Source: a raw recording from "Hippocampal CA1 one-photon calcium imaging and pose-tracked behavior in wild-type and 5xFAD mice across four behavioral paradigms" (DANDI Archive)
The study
The authors image dorsal hippocampal CA1 in freely moving mice in open fields and a contextual fear task. In the plain open field and fear task, wild-type and 5xFAD (amyloid model of Alzheimer's disease) mice received saline or the NMDA-receptor antagonist MK-801. The collection is for asking how CA1 cells represent place, movement, objects and context across days, genotypes and treatments.

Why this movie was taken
It is one routine session of many, not chosen for what it shows. A 12-month-old male 5xFAD mouse explores a round 98 cm arena on day 2 of 3; the clip starts 598 s into the session, about 12 min after saline. GCaMP6s (AAV, CAG promoter) brightens as calcium rises in active neurons, seen through a GRIN lens. Left: fluorescence, fixed contrast. Right: local dF/F above each pixel's 30th percentile, diffuse background removed, black 0 to white +16.1%; field-wide changes show only on the left. 178 frames, about 0.34 s apart, each averaging 10 of the authors' motion-corrected, lossily compressed frames (blocky texture); 2.41 µm per pixel. Scored speed is mostly 0-2 cm/s until about 28 s, then mostly 4-12; rearing 19.6-20.1, 27.2-28.7, 42.7-46.2 s; by the wall 35.1-40.1 s; in the centre 46.9-56.2 and from 58.1 s.

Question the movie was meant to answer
Which spots change in brightness, when, and does their activity vary with the mouse's speed, rearing or arena zone?

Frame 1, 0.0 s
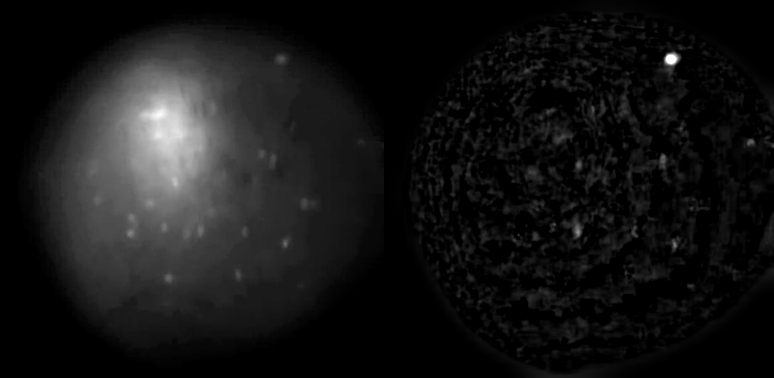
This is dorsal CA1, where pyramidal cells packed into a thin layer combine CA3 and entorhinal input under the control of local interneurons. When they fire, especially in bursts, calcium enters through voltage-gated channels and GCaMP6s brightens, then fades over a second or more, so each flash is a smeared report of recent spiking. In other work, many of these cells fire at particular places during running under theta rhythm, while during pauses brief sharp-wave ripples recruit small groups. The CAG promoter is not specific to excitatory cells, so some spots could be interneurons. This 5xFAD mouse received only saline, so NMDA receptors are not drug-blocked; at 12 months amyloid pathology should be advanced, though plaques are not visible here.

The network is now sparsely active while the mouse is nearly still. One cell near the edge of the field saturates the dF/F scale, so its calcium is strongly raised; one frame cannot tell a recent burst from continuing firing. A few others are only faintly above baseline. Most of the dozen or more spots in the raw view have little dF/F signal, so their brightness is resting fluorescence, perhaps from strong expression or raised baseline calcium. The broad glow is probably dense expression and out-of-focus tissue, not synchronous firing.

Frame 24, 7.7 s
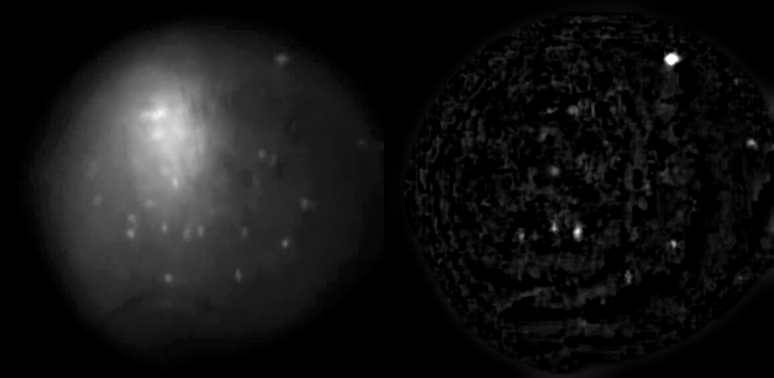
CA1 stays sparsely active while the mouse is mostly still, but its cells are active on very different timescales. The cell near the field edge stays clipped in dF/F for nearly 8 s, and in the unclipped raw view its brightness barely changes. GCaMP6s would have decayed substantially after a single burst, so this cell is probably firing steadily, or holds raised calcium without much firing; nothing in its flat trace looks like separate bursts. It could be an interneuron or a persistently active pyramidal cell. Hyperactive neurons are reported near plaques in other amyloid mice, but in freely moving APP/PS1 mice hyperactive CA1 cells were rarer than in controls during quiet wakefulness (PMC9723144), so amyloid is not an obvious cause here.

A second cell, in the central cluster, builds gradually to a peak around 5-6.4 s, then dims slightly, suggesting added spikes outpaced calcium clearance. In contrast, patches within the densely fluorescent region brighten together by 1.3 s and mostly fade by 5 s, and a neighbouring spot flares near 6.4 s and has lost over half its rise by 7.7 s. These are probably brief bursts, some out of focus. Ripple recruitment is possible during immobility, but calcium imaging at this rate cannot show it.

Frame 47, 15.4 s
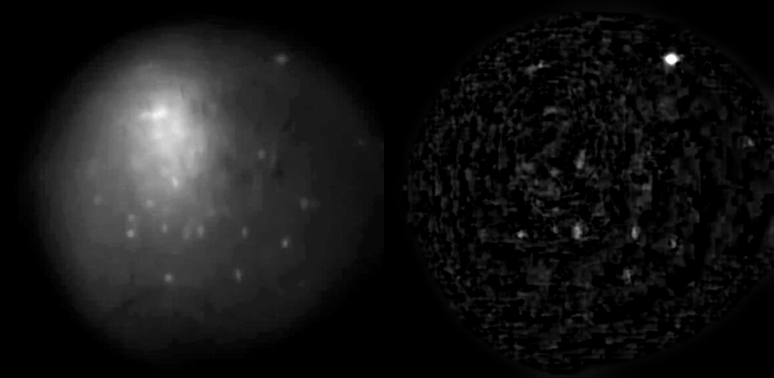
While the mouse stays mostly still, CA1 activity passes between different cells rather than rising across the network. Around the densely fluorescent region, separate sources flare: one near its lower margin appears at 7.7 s and peaks by 8.1 s, an elongated patch at its upper margin rises at 11.4-11.8 s, one inside it follows within half a second and peaks near 12.4 s, and a weaker one nearby appears at 14.1 s. The first loses half its rise in about 1.3 s and the inner one in about 1.7 s, as expected when GCaMP6s decays after a short burst. The elongated patch could be a process or a blurred, out-of-focus cell. Most of these onsets are seconds apart, which argues against one shared recruitment event, though the two near 12 s could share one and ripples remain unresolved.

The field-edge cell stays saturated for the whole 15 s, and the central-cluster cell stays raised until about 14 s, dimming by 15.4 s. Such plateaus outlast GCaMP6s decay, so repeated firing probably sustains them, and neither needs running. A cell beside the cluster is now rising modestly, while the one at the far margin has faded since 11.4 s.

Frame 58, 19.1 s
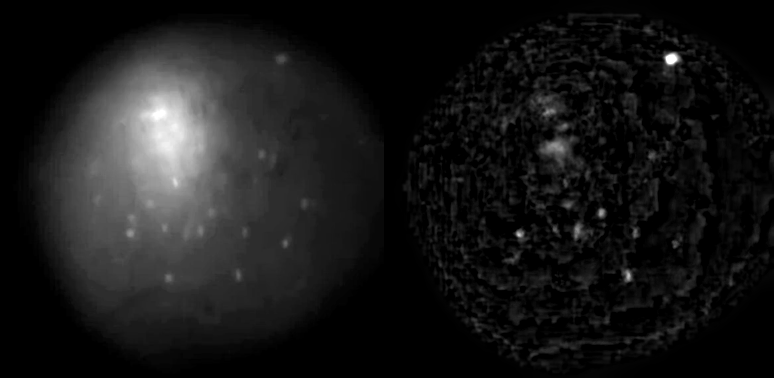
A cell just below the densely fluorescent region gives the clearest single burst so far. It is silent at 16.1 s, saturates dF/F by 16.8 s, then fades steadily, halving in about 2 s and keeping about a third at 19.1 s. That fast rise and slower decay fit a brief volley of spikes followed by calcium clearance and slow GCaMP6s unbinding, unlike the field-edge cell, which stays steadily bright and is probably still being driven.

Other cells follow in a staggered sequence. Diffuse patches in the dense region appear at 16.1 s and vanish by 16.8 s; a compact source there lights at 17.5 s, a neighbour joins at 18.5 s, and by 19.1 s broader, probably out-of-focus signal replaces them. Near the cluster, another cell rises between 17.8 and 18.5 s, while one farther below builds gradually, suggesting accumulating spikes. The central-cluster cell brightens again, so its dimming at 15.4 s was not the end of its activity.

From about 18 s the raw glow of the whole field also begins to climb, by over 10% at 19.1 s. That could be summed activity in out-of-focus cells and processes, or blood-flow or focus changes. All this precedes the scored rear at 19.6 s, during mostly slow behaviour; one rear cannot establish anticipation.

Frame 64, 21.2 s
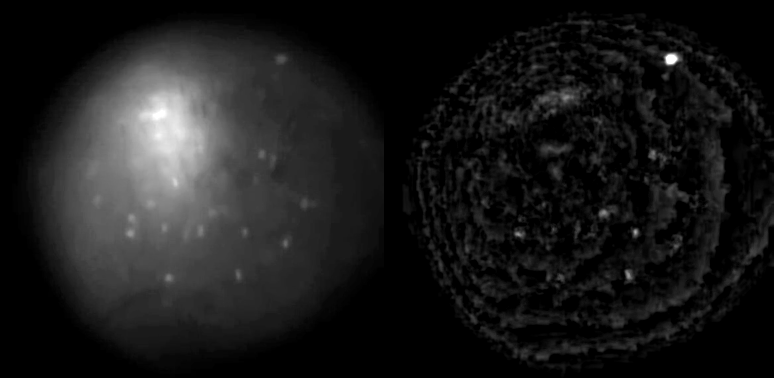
Around the brief rear at 19.6-20.1 s, CA1's diffuse raw glow rises across the whole field, while the resolved cells show no shared burst. The glow, climbing since about 18 s, is some 20% higher by 20.1 s and holds there to 21.2 s. The haze in such microendoscope images can be summed calcium in many axons and dendrites, as shown in striatum (PMC6338468), but blood flow, focus or stray light could also contribute. It began before the rear, so the rear as scored did not start it.

Several resolved cells meanwhile wind down. In the densely fluorescent region, the blurred lower source is compact and bright through 19.8 s, then fades over about a second to a faint remnant, consistent with calcium clearance and slow GCaMP6s decay after a burst. One cell in the cluster fades to about a third by 20.8 s and others weaken, suggesting their firing has slowed.

The field-edge cell stays bright, and the cell below the cluster stays raised, probably through continued spiking. Another cell beside the cluster strengthens modestly by 20.8-21.2 s, as signal at the dense region's upper margin spreads into a band, perhaps a different out-of-focus source. The ragged bands that appear farther out strengthen together with the glow, so they are probably what background subtraction leaves of it, not recruited cells.

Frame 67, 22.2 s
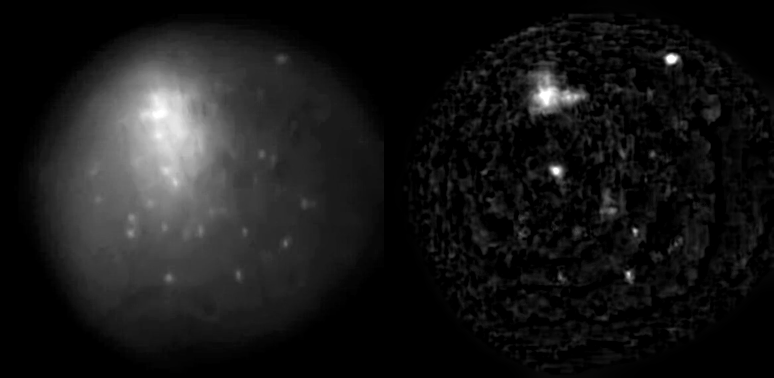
Two groups of cells in and around the densely fluorescent region become active within a second of each other, about 1.5 s after the rear, during mostly slow behaviour. A compact cell low in that region, barely above baseline at 21.2 s, nears the top of the dF/F scale by 21.5 s and stays bright through 22.2 s, with a new spot also visible in the raw view. That abrupt rise fits a burst of spikes; GCaMP6s decay alone could account for much of the hold.

At the upper margin, the faint band first sharpens into one source at 21.5 s, then an adjacent source rises and saturates by 22.2 s with a broad halo. This probably reflects at least two cells firing in turn, the second partly out of focus, though overlapping processes could contribute.

Elsewhere, the cell beside the cluster becomes blurred and weaker. The field-edge cell still clips dF/F, but in the raw view it is over 10% dimmer than at 21.2 s, the first sag in its plateau. The outer bands subside as the field-wide glow eases, supporting residual background over recruitment.

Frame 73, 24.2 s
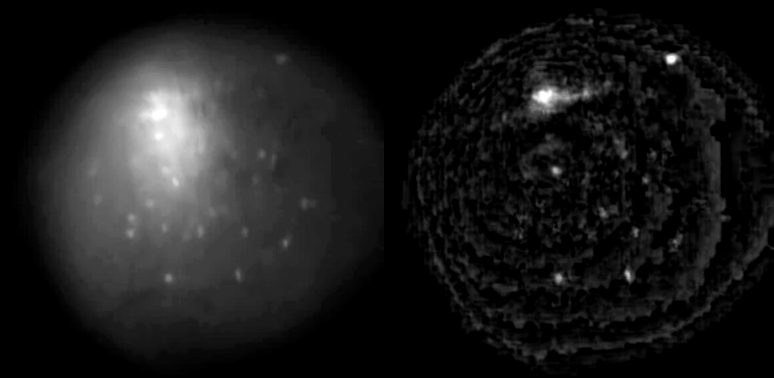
The two recently active groups in the dense region now part ways, suggesting that one burst has ended while firing continues at the upper margin. The compact cell low in that region stays bright to about 22.5 s, then dims steadily to a little over half its peak by 24.2 s. That supports the earlier burst reading: spiking has probably stopped or slowed, leaving calcium clearance and GCaMP6s decay. The upper-margin source keeps a saturated core for the full two seconds; behind the clipping it is level until about 23.5 s and then begins to ease, so further spikes probably sustained it for at least a second. Its side arm becomes a longer, thinner streak by 24.2 s, perhaps an active process or another out-of-focus source.

The field-edge cell still clips dF/F, but its raw signal keeps falling and by 24.2 s is more than a quarter below its plateau, so its drive is weakening while the mouse is still slow.

A cell at the lower margin of the field, bright at rest, rises gradually from 22.8 s, suggesting modest added spiking. Bands around the periphery strengthen with the field-wide glow at the same time, so background could contribute; the bands themselves do not look cellular.

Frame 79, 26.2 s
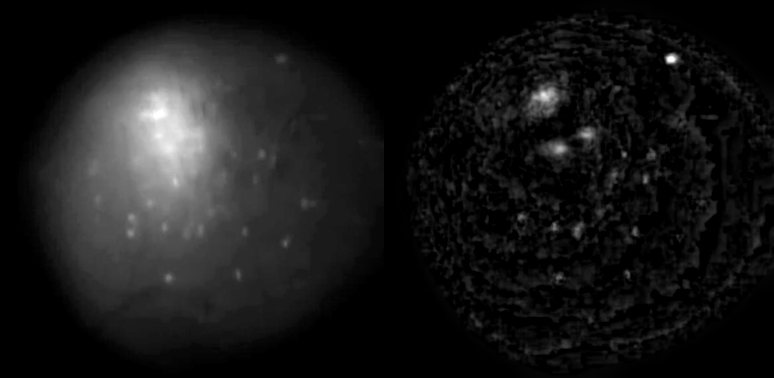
Activity in the densely fluorescent region passes from its upper margin to other sources deeper inside while the mouse remains mostly slow. The upper-margin source loses its side arm by about 25.2 s and dims gradually to a diffuse patch, suggesting its firing has slowed and calcium is clearing. The arm disappears well before the main source, so it was probably a separate cell or process with its own time course. The compact cell low in the region is almost gone by 25.2 s, completing its decay.

Near that cell, a blurred source builds from 25.2 s and holds through 26.2 s, when a neighbour at the region's side brightens within one frame. These are probably two cells starting bursts at different times, partly out of focus. They precede the rear scored at 27.2 s, but similar handovers occurred without rearing.

Two cells at the lower margin fade as the peripheral bands and field-wide glow weaken, so background remains a plausible contributor there. The field-edge cell still clips dF/F but pauses near 70% of its plateau in the raw view, a much slower fall than the decays of single bursts, so it is probably still partly driven.

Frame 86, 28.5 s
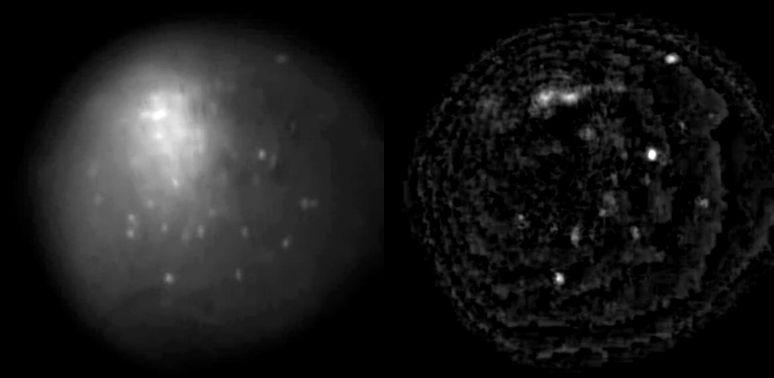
One cell to the side of the densely fluorescent region fires strongly around the second rear. It is faint at 26.2 s, climbs at 26.5 s, saturates dF/F by 26.9 s and stays clipped through 28.5 s. In the raw view it peaks near 27.5-27.9 s and has eased slightly by 28.5 s. The steep rise fits a burst, with further spikes or slow GCaMP6s decay holding it up. Because it starts before the rear scored at 27.2-28.7 s, rearing as scored cannot have triggered it; preparatory movement, place or coincidence remain possible.

The paired sources deeper in the dense region fade in sequence, the lower first and its neighbour after about 27.5 s, supporting separate bursts. At the upper margin, the side source returns by 28.2 s beside a persisting patch and strengthens, further evidence that it is a separate cell or process.

The field-edge cell now drops visibly below the dF/F ceiling and is about 40% down in the raw view, before sustained walking has begun. The bright-at-rest lower-margin cell builds from 27.5 s, probably through added spiking, but peripheral bands and field-wide glow return with it, so background may contribute.

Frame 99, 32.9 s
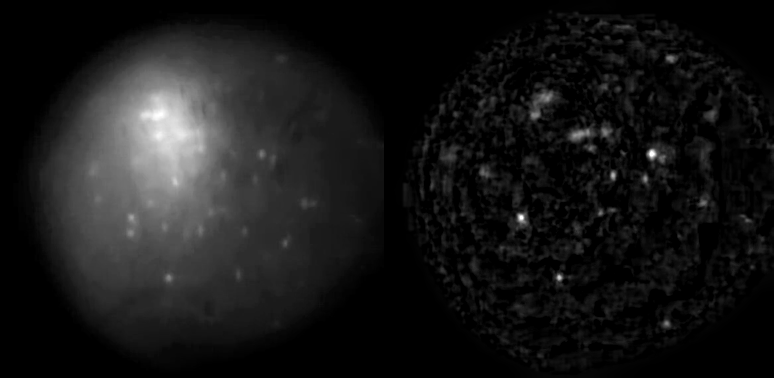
CA1 changes which cells are active as the mouse shifts from near-stillness to walking, without a shared burst in the resolved cells. The diffuse raw glow peaks at 30.2-30.6 s, in the fastest walking so far, about 15% above its level at 26.9 s, and then partly subsides.

The field-edge cell keeps dimming and by 32.9 s is more than half down. Its fall began near 21.5 s, about 7 s before sustained walking, so walking did not start it; the long decline means its drive weakened gradually.

New cells join at different times. One at the opposite lower margin appears by 30.2 s, stays bright to 32.2 s and then fades, like a short burst. One of a close pair brightens from 30.9 s and is still strong at 32.9 s. A patch at the side of the dense region lights by 31.6 s, then a neighbouring source strengthens beside it, probably separate out-of-focus cells or processes.

The upper-margin side source fades by 30.9 s while its partner persists, again behaving independently. The cell that fired before the second rear loses its initial peak by 29.6 s, then holds a level plateau well after the rear. That favours an opening burst followed by sustained firing, not slow decay, and shows its activity is not confined to rearing.

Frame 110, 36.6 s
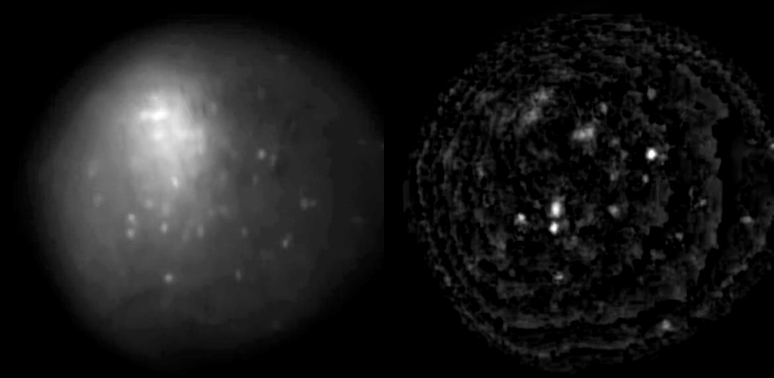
Two neighbouring cells below the densely fluorescent region begin firing about a second before the walking mouse is scored at the wall (from 35.1 s). Neither stands out at 34.2 s; by 34.9 s the lower one is a compact spot and the upper a faint blur, and both climb to near the top of the dF/F scale by 35.9-36.6 s. A climb over one to two seconds fits successive spikes adding calcium faster than it clears. The upper cell starts weaker but ends broader and brighter, so the two are probably distinct, though blur may mix their signals. Place or wall-related tuning could drive them, but one approach cannot separate this from movement or coincidence.

Other cells wind down separately: the active member of the close pair dims after about 35.3 s, and the elongated source beside the dense region by 36.6 s. The field-edge cell reaches a faint remnant, ending a fade of about 15 s, far slower than the roughly two-second half-decay of a single burst here. The cell active since before the second rear holds a level plateau in the raw view, so it is probably still firing. The bright-at-rest lower-margin cell dips at 34.9 s just as the peripheral bands vanish, then partly recovers with them, strengthening the case for a background contribution there.

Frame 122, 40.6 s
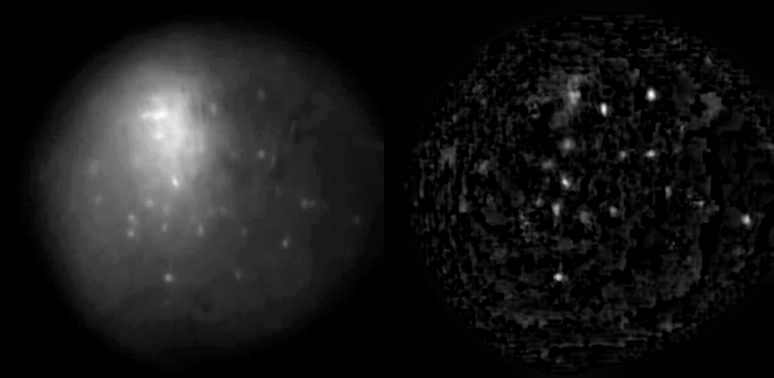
CA1 replaces much of its active set while the walking mouse stays by the wall. Of the pair that rose on its approach, the lower cell fades first, is below half by 39.0 s and nearly gone by 40.0 s, and the upper dims mainly after 38.6 s. Their separate declines support two distinct cells. Both declines begin before the mouse is scored as leaving at 40.1 s, arguing against a steady wall signal, though a smaller place field along it remains possible.

Other cells start at different times. One beside the dense region brightens by 37.3 s and persists, while one at its lower tip builds from 37.9 s, visible in the raw view too. Just above that, another appears at 39.0 s, holds for about a second and is half gone by 40.6 s, probably a short burst.

The cell active since before the second rear finally dims from 39.3 s, as one farther up brightens by 40.0 s, probably independently. The bright-at-rest lower cell strengthens even as the peripheral bands weaken at 40.6 s, favouring real spiking this time.

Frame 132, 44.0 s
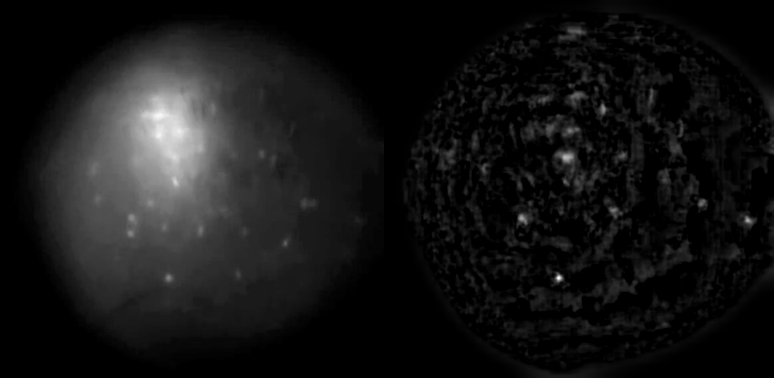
CA1 dims across the whole field in the raw view as the walking mouse begins its third rear (scored from 42.7 s) and slows. The diffuse glow falls about 20% between 42.3 and 44.0 s. Lower activity in many out-of-focus cells and processes could explain this, as could blood flow or a change in stray light or focus; the movie cannot separate them. The glow rose around the first rear, so rearing itself has no fixed effect on it.

Resolved cells change hands at the same time. The cell that brightened at 40.0 s and the one beside the dense region stay strong to about 42.3 s, then dim, the first vanishing by 44.0 s. These declines over one to two seconds suggest firing has slowed and calcium is clearing. The lower-tip cell follows a similar course but remains visible in the raw view, so a changing local background may exaggerate its loss.

Inside the dense region, faint diffuse signal around 43.0-43.3 s gives way by 43.7 s to a bright core with a halo, probably a new, partly out-of-focus burst. A cell on the opposite side of the field from the far-margin cell also strengthens by 43.3 s and holds. Both rises accompany rearing, but a single rear cannot show tuning. The bright-at-rest lower cell persists as the peripheral bands come and go, further favouring real, sustained spiking there.

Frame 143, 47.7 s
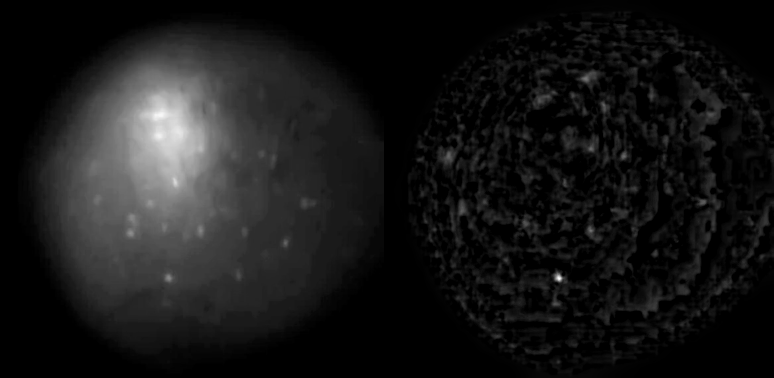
CA1 reaches its quietest spell of the minute as the rearing mouse nearly stops, and only its diffuse glow recovers as it moves into the centre of the arena. The raw glow is lowest from 44.3 to 45.7 s, then climbs back by about 15% at 47.7 s as walking resumes, so glow and movement again change together. One lower-margin cell is left clearly active.

The burst inside the densely fluorescent region first spreads into a second, adjoining patch at 44.7 s, probably another out-of-focus source. Both then dim to a diffuse remnant by 47.7 s, as expected when firing slows and calcium clears. One cell in the cluster stays bright to about 45.3 s, then fades within about a second. Since these declines start before the rear is scored as ending at 46.2 s, they do not mark its end.

Two weaker sources between the dense region and a close pair on its far side rise at 44.7 s and are mostly gone by 47.0 s. One member of that pair strengthens around 46.3-47.0 s, then drops just after the mouse enters the centre (46.9 s); the shifting background there makes a place response doubtful.

The bright-at-rest lower cell persists through rearing and centre entry, so its activity is tied to neither.

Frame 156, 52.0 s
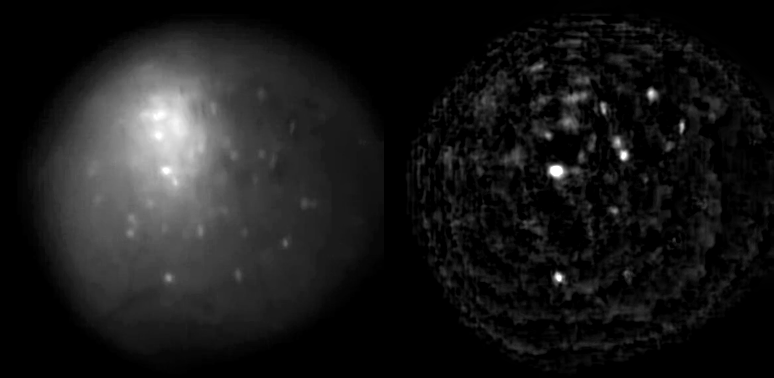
CA1 moves from its quiet spell to a new active set as the mouse walks faster in the centre, most strikingly through a cell just above the lower tip of the densely fluorescent region. It gives a small, brief rise at 48.0-48.4 s, then jumps to saturation between 49.7 and 50.0 s, stands out in the raw view and stays clipped at 52.0 s. The raw signal keeps rising slightly to about 51.4 s before easing, so an intense burst was probably followed by about a second of further spikes. A tail extends toward the lower tip at 50.7 s, shrinks by 51.4 s and is nearly gone by 52.0 s. This may be its dendrite, where calcium usually clears faster than in the soma, or a separate process.

Beside the dense region, a close pair and two cells farther out emerge around 49 s and strengthen together to about 51.4 s, more coordinated than earlier handovers. Shared place-related or movement-related drive is possible. They keep strengthening as the field-wide glow, restored by 48.4 s, eases again, so background alone does not explain them. An upper-margin source flares at 48.7-49.0 s and wanes, while the bright-at-rest lower cell persists.

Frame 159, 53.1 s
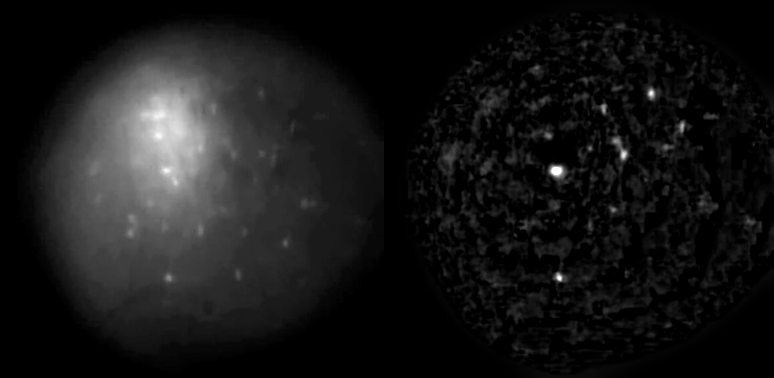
The cells that rose together in the centre of the arena now decline at different rates, so their shared onset did not lead to a shared time course. In the close pair beside the densely fluorescent region, the upper member dims most, to a diffuse patch by 53.1 s, while the lower weakens but stays distinct. Of the two cells farther out, one holds to about 52.7 s and then fades, while the other dims only slightly. This probably reflects firing that slows at different times, with calcium clearance and slow GCaMP6s decay setting the gentle slopes. A peripheral band nearby flares at 52.4 s and is largely gone by 52.7 s without matching changes in these cells, so background looks less likely as their main cause.

The cell above the lower tip stays clipped, now for about three seconds, but in the raw view it has fallen by about a fifth since 52.0 s. Its firing has therefore probably slowed, and clipping alone makes it look steady. Diffuse signal in the dense region fades, and no new cell clearly joins while the mouse remains in the centre.

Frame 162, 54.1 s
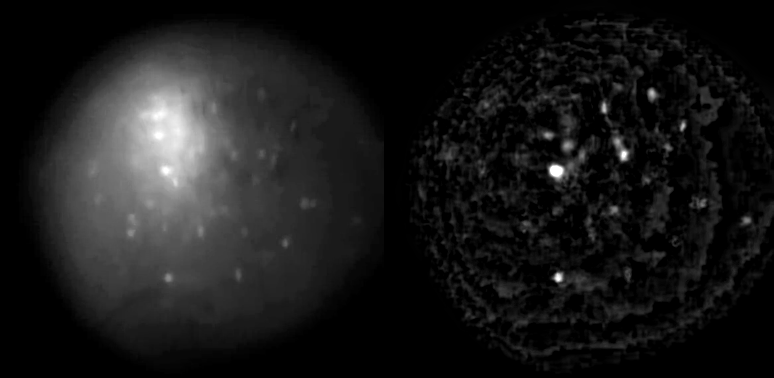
The cell just above the lower tip of the dense region fires again before its first burst has cleared. Its raw signal, which had been falling, turns up between 53.4 and 53.7 s and regains about a fifth, and its saturated core widens at the same time. Clearance after a single burst should only shrink it, so renewed spiking fits best.

In the close pair beside the dense region, the lower member dims at 53.4 s and then recovers, with its partner partly following. Their decline has therefore stalled, probably because a few further spikes offset calcium clearance. The two cells farther out weaken slightly. Within the dense region, a diffuse patch emerges at 54.1 s, perhaps an out-of-focus cell starting a burst, but one frame cannot establish that.

The field-wide glow rises again by under a tenth as the mouse moves on, peripheral bands return with it, and ragged rings appear around resting cells, so these smaller changes are tentative. The mouse remains in the centre throughout, so zone alone does not explain them.

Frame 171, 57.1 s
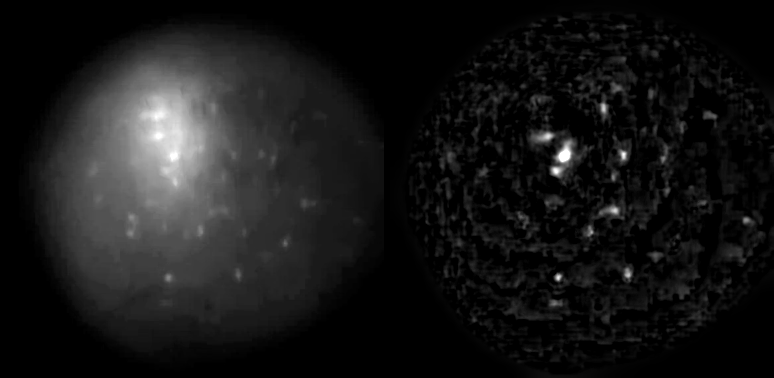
Activity within the densely fluorescent region passes to neighbouring cells as the cell above its lower tip winds down. That cell's raw signal falls steadily from about 54.4 s, although dF/F stays clipped until about 56 s, and by 57.1 s it is below half its level at 54.1 s. Its firing has probably slowed after the second burst, leaving calcium clearance and GCaMP6s decay.

Just above it, another cell jumps from diffuse signal at 55.1 s to saturation by 55.4 s and stands out in the raw view, fitting a strong burst; it holds its level to 57.1 s, so spikes probably continue. Its elongated shape reaches the earlier diffuse patch, which may be its process or a separate cell. A source to its side is already bright at 55.1 s, gains a tail, then dims by 57.1 s.

The raw glow of the field peaks at 55.1 s, during faster walking, and then subsides. The cell rises precede the scored centre exit at 56.2 s, so leaving did not trigger them. The close pair's upper member and the two cells farther out fade at different times. A lower-margin cell strengthens by 57.1 s as the nearby bands weaken, favouring real spiking.

